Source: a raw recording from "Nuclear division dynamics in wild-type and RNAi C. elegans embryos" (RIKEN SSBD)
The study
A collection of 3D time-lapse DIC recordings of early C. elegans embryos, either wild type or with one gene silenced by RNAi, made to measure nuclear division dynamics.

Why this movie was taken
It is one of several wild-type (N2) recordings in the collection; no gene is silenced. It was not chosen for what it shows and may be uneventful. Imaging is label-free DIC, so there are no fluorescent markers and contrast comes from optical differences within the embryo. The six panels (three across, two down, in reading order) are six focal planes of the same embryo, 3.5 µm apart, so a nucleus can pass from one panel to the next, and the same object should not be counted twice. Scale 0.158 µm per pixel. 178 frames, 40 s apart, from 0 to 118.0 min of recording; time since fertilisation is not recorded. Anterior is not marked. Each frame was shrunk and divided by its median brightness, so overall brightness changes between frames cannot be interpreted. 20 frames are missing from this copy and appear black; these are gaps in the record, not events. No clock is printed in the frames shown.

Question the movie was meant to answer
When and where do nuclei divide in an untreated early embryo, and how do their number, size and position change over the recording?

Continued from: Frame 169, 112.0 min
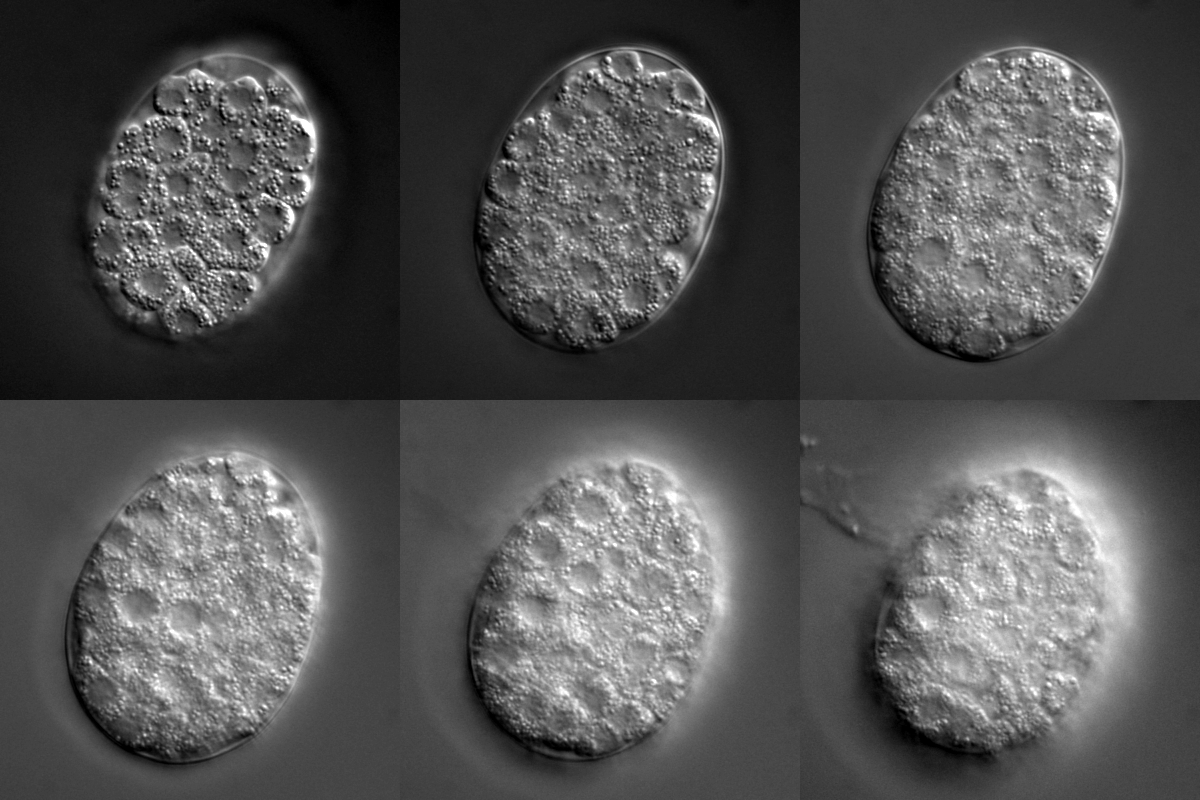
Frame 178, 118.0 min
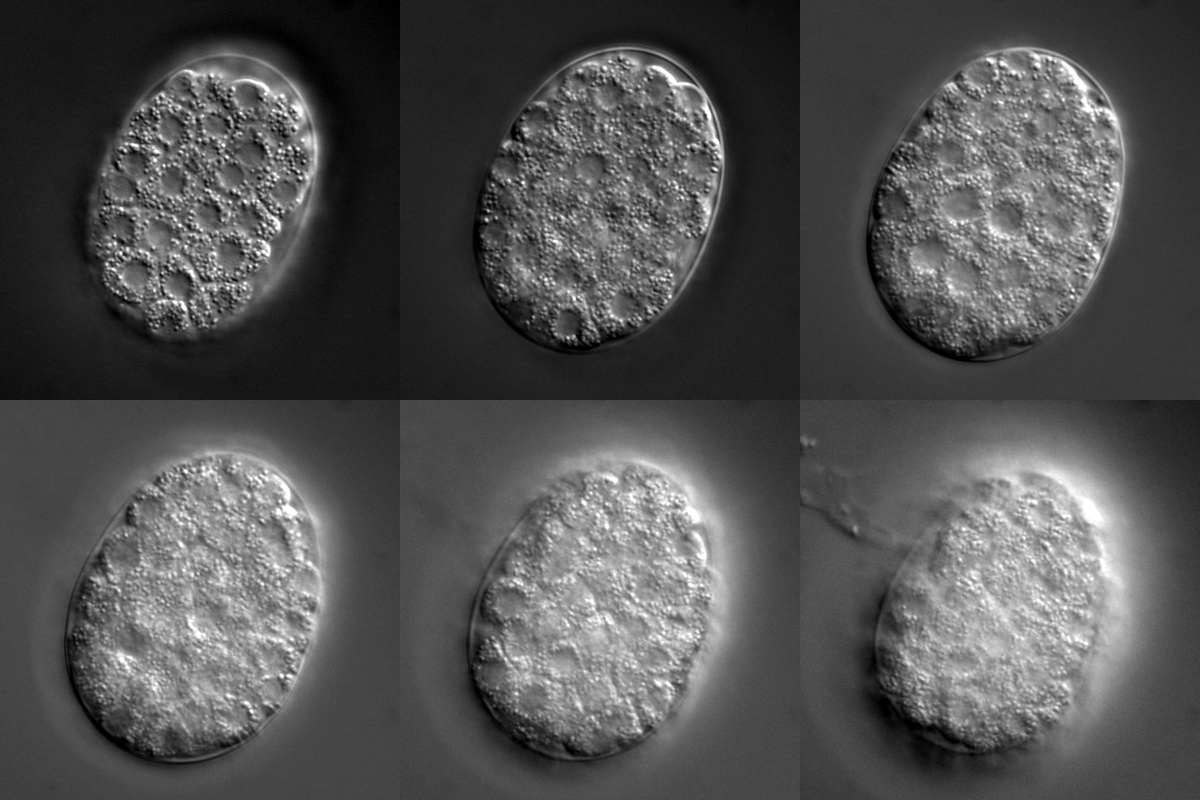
The AB lineage leaves mitosis and rebuilds an interphase surface layer. In the first plane, the patches thought to be re-forming nuclei become distinct round nuclei by about 114 min and sharpen through 118 min, consistent with continued nuclear import. Many surface bulges flatten and the cells pack together, as post-mitotic cortices probably relax and adhesion broadens contacts. Two crisp nuclei also stand out at the posterior pole in the second plane around 115 min, probably C-lineage.

The two large interior nuclei of the anterior pair, probably Ea's daughters, fade from the fourth plane around 114 min, but a matching pair appears in the third. There it joins the more posterior pair, so four large nuclei lie together and stay intact to the end. The anterior pair has therefore probably shifted in depth rather than entered mitosis, displaced by neighbours or a slight roll; focus drift could contribute. The persistence of all four supports a slow gut-lineage cycle, although their identity remains unproven.

Deeper, several nuclei in the fifth plane lose definition by 117.3 min. This could be breakdown in other lineages or the same change in depth. The recording ends with lineages still out of phase.

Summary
This untreated embryo divides its cytoplasm among founder lineages, each with its own clock, without visibly growing. Its zygote cleaves unequally by 2.0 min into AB and P1. AB cleaves at about 13–15 min and P1 at 16–17 min, fitting known PAR-dependent differences in spindle position and mitotic timing. ABa and ABp then divide on skewed spindles at 27–28 min, giving the first visible left–right difference. EMS follows by 30.7 min and P2 by 34.7 min, making eight cells. The AB cells divide again near 42 min, then MS, E and C in turn from 48 to 53 min. Later AB waves come near 57–61, 79–86 and 106–112 min; envelope breakdowns are about 18, 22–24 and 25–28 min apart. Cells repeatedly round up and part in mitosis, then flatten together, probably as cortical tension falls and adhesion spreads contacts. The probable E daughters stay out of the 79–86 min wave. Ea moves inward, a ventral neighbour closes over it, and Ep then Ea divide at about 88–94 min, 40–45 min after E cleaved. The embryo ends with an estimated 80–90 cells, still out of phase between lineages.

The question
Partly answered. Through about 53 min, the planes show clearly which cell divides, when and roughly where: 2 cells by 2.0 min, 4 at 16.7, 6 near 28, 7 by 30.7, 8 by 34.7, 12 by 42.7 and 15 by 53.3. Nuclei swell through interphase, vanish at envelope breakdown and re-form small in paired daughters, then move toward cell centres. Peak size falls over successive cycles, as the large ABpl nucleus at 36.0 min and the small surface nuclei at 65.3 and 118.0 min show. After about 60 min, wave timing stays readable and some MS, E and C descendants can be followed, but total counts depend on known lineage. P3 probably divides near 60 min; its daughters' fates, exact division times and absolute nuclear volumes are not resolved.

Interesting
1. The first furrow is strongly one-sided: a notch lies on one flank at 0.0 min and deepens far ahead of the opposite side. Unilateral furrowing is usual in this zygote and needs anillin and septins, which make myosin accumulate unevenly in the ring (PMC12013513). That may explain it, though an earlier indentation could bias it. I am confident of the asymmetry, not the cause. Imaging tagged myosin, with and without anillin or septin RNAi, would test this.

2. ABpl shifts ventrally (33–41 min) while some neighbours move oppositely, within a squat embryo (about 50 by 39 µm, a ratio of 1.3, against about 1.5 in another wild-type recording of the collection). This suggests active chiral movement, perhaps modified by confinement or flattening. I am moderately sure; rolling may contribute. Membrane and myosin markers in shells of different shape, with shell rotation tracked, would separate these.

3. Four large interior nuclei stay intact through the last AB wave and lie together in the third plane by 115–118 min. They trace back as two pairs to the probable Ea and Ep divisions, so they are probably the four E cells, delayed in the cycle and keeping larger nuclei. Their lineage is likely but unproven without a marker. An end-1 or elt-2 reporter with labelled histone would test it.

